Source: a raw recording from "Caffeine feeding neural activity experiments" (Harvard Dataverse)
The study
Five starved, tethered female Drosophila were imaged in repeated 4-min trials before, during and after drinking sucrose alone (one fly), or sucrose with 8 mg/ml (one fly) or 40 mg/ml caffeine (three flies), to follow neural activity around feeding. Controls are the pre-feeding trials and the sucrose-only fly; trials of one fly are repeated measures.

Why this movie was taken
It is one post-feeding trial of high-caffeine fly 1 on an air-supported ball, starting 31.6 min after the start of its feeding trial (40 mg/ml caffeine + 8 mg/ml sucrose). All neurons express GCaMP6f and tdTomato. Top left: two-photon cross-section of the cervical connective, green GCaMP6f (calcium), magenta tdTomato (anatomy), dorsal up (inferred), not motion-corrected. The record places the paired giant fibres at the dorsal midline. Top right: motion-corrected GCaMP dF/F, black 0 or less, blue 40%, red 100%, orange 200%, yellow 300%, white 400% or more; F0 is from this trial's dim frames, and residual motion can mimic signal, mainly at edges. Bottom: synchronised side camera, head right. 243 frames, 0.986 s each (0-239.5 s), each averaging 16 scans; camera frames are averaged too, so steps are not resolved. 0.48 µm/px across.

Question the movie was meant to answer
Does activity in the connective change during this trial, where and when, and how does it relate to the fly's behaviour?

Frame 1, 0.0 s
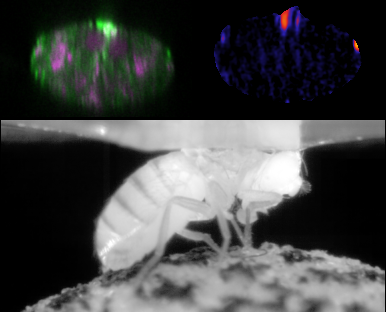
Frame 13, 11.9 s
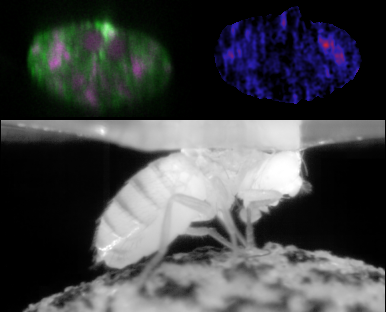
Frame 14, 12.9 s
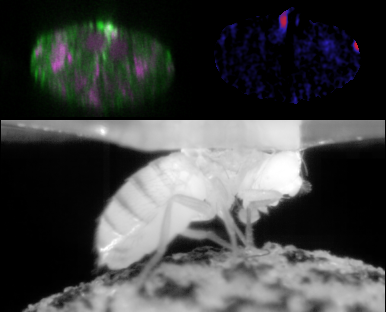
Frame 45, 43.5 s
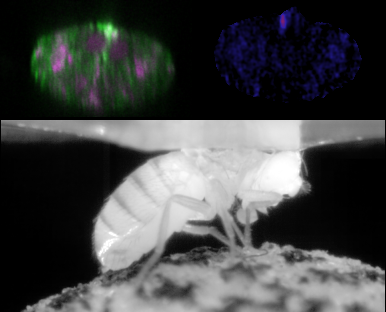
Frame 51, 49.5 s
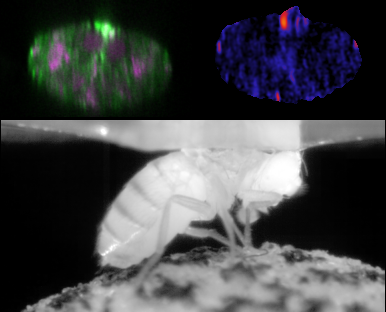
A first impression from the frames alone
Widely separated dorsal midline and lateral-edge sites pulse together while most of the connective is silent. At 0.0, 33.6, 47.5, 51.5, 115.8, 136.6, 163.3 and 239.5 s the dorsal midline signal is high together with one lateral edge and usually a weaker patch on the other. At 19.8, 81.2, 101.9 and 184.1 s all are off. My earlier notes found r = 0.8-0.9 between the sites, several-fold raw GCaMP changes and much smaller tdTomato changes. Inference: one sparse class of axons with distributed positions and a shared input, perhaps modulatory or neurosecretory, or peripheral neurites on the connective surface rather than ordinary tract axons. No visible movement accounts for the pulses. The edge on the stronger side is clipped by the mask, so its amplitude is unreliable.

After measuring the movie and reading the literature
Four separated nerve-cord spots often pulse together
In one recording of one tethered fly about half an hour after it drank caffeine, four separate spots in a cross-section of its neck nerve cord (two near the top midline, one at each side edge) kept brightening together, all four in 20 of 33 pulses, while most of the cord stayed quiet; which nerve fibres they are, and why they fire together, is not known.

What is not known comes first. No marker, volume or baseline trial of this fly was available, so cell identity, shared input and any effect of caffeine are untested. The one identity test that could be run, whether the spots encode rest, came out against.

What is seen: in one trial of one fly, about 32 minutes after the start of its caffeine feeding, four spots in the neck connective brighten together while most of the cross-section is quiet. Two lie by the dorsal midline and one at each lateral edge. Of 33 pulses at the main midline spot, the left edge joined 32, the right edge 25, the second midline spot 22, and all three 20. In 59 frames when the midline spot was off, none of the others was on. Pulses are so frequent that chance overlap is high: the all-four count equals the largest of the time-shifted controls. The traces are the stronger evidence: r is 0.93, 0.82 and 0.82 with the midline spot, against shifted maxima of 0.23 or less for the two edges. Nearby patches and two other active edge sites do not follow.

Could the imaging make it? The anatomical red channel rises too, and using it raw as a control abolishes much of the coupling. But red rises by a near-constant 12-13% of green at all four sites, as bleed-through would; with this removed, coupling stays at 0.77-0.92. In-plane shift does not predict the pulses. Twenty red components predict D with R2 0.44, which I cannot explain, so axial motion is unlikely but not excluded. Averaging 16 scans hides delays below one second, but would not link distant spots and skip those between.

The spots are not one locked unit: the right edge can be dark while the midline is bright, and two of the first reader's "off" times had moderate midline signal. Links to movement are weak: middle-leg posture 0.26, proboscis 0.20, uncorrected.

The exact set appeared in 0 of 5 other movies. Looser dorsal-to-dorsolateral coupling appeared in 3 of 5, one before feeding; another dorsal site in that movie was uncorrelated with its edges.

The source paper's text reports walking activity and global caffeine waves, not this; its figures were unavailable. The nearest paper, Aymanns et al. 2022, places rest-encoding descending axons near the giant fibres and at the lateral extremities. The positions match, the rest code does not. 

Verdict: a real, sparse, partly synchronous signal, probably a new instance of known kinds of connective activity, in one fly.

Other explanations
1. Motion or edge artefact, axial included (about 10%). Against: D vs y-shift -0.05, x-shift 0.16; neighbouring edge patches uncoupled; constant dR/dG. For: the sites lie at edges; tdTomato components outside the sites predict D with cross-validated R2 of 0.01 (5), 0.23 (10) and 0.44 (20 components), unexplained; a single plane cannot exclude all axial motion. 
2. Optical or electronic crosstalk from the bright core (about 3%). Against: different scan rows; core-D r only 0.59; Rt drops out while D is high. Dr lies beside D and the core, so some of its correlation may be spill-over. 
3. Peptidergic or neurohemal surface fibres, the first reader's idea (about 15%). For: superficial, slow irregular pulses. Against: no marker; searches found no matching arrangement. 
4. Posture- or proboscis-related axons (about 15%). For: middle-leg posture PC1 vs D r=0.26, vs Rt 0.25 (0 of 228 shifts as large, uncorrected over roughly 70 tests); proboscis motion vs D 0.20, p=0.018. Against: weak; that posture PC also tracks bulk (0.21); camera-map maxima do not exceed their null maxima. 
5. Local caffeine effect on calcium stores (about 10%). For: dose; the paper raises it for its waves. Against: four selective distant spots; looser coupling before feeding in another fly. 
Rivals 3-5 and the rest-type identity are subdivisions of real calcium signal, and the remainder is an unidentified type.

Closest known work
Nearest: PMC9605690 (Aymanns et al., eLife 2022; opened), same connective section, descending neurons only. Same: rest-encoding descending axons medially near the giant fibres and at the lateral extremities. Differs: GCaMP6s, brain-only expression, no caffeine; the passages read do not describe medial and lateral spots pulsing together at rest, and here a rest code was not found. Left as new: only the co-pulsing of these sites within a largely quiet connective, in one trial of one fly. 
PMC10076225 (Chen et al. 2023; opened in part): synchronous bilateral walk-encoding ascending pairs; identified lines, behaviour-linked. 
PMC9411199 (Hermans et al. 2022; opened): same data; global waves. 
PMC12222017 (neck connectome; opened in part): anatomy, no activity. 
PMC12410877 (SIFamide; opened in part): four peptidergic cells with processes through brain and cord; no connective recording in the passages read; number match only.

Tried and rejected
- Raw red as a regressor cut D-Rt to 0.09, D-Dr to 0.22 and D-L1 to 0.45. Taken alone this meets the first reader's refutation condition; I judge it over-correction because red carries a near-constant 12-13% of green, and with that removed coupling returns. The bleed fraction is inferred from these data, not calibrated. 
- Rest code: tested, against. 
- Sharp periodicity: none. 
- Behaviour: weak posture and proboscis links only. Positive control: bulk GCaMP exceeds its null in camera intensity (0.45 vs 0.37) and motion maps (0.38 vs 0.30). 
- Best-pixel search across movies gave r of at least 0.66 to both sides in all six; unspecific, since it maximises over many pixels, but it means maximal r alone does not single out this movie, although its values (0.92, 0.87) are the highest pair. 
- Raw processing: each frame averages 16 scans, is binned 3x3 and lightly smoothed. Averaging hides lags below 1 s and may merge adjacent fibres; it could not create correlation between sites tens of micrometres apart while patches between them stay uncoupled. No projection is used; the whole trial is analysed. About 5% of D pixels saturate in its brightest frames. 
- Colour tables first indexed on the wrong axis, redone.

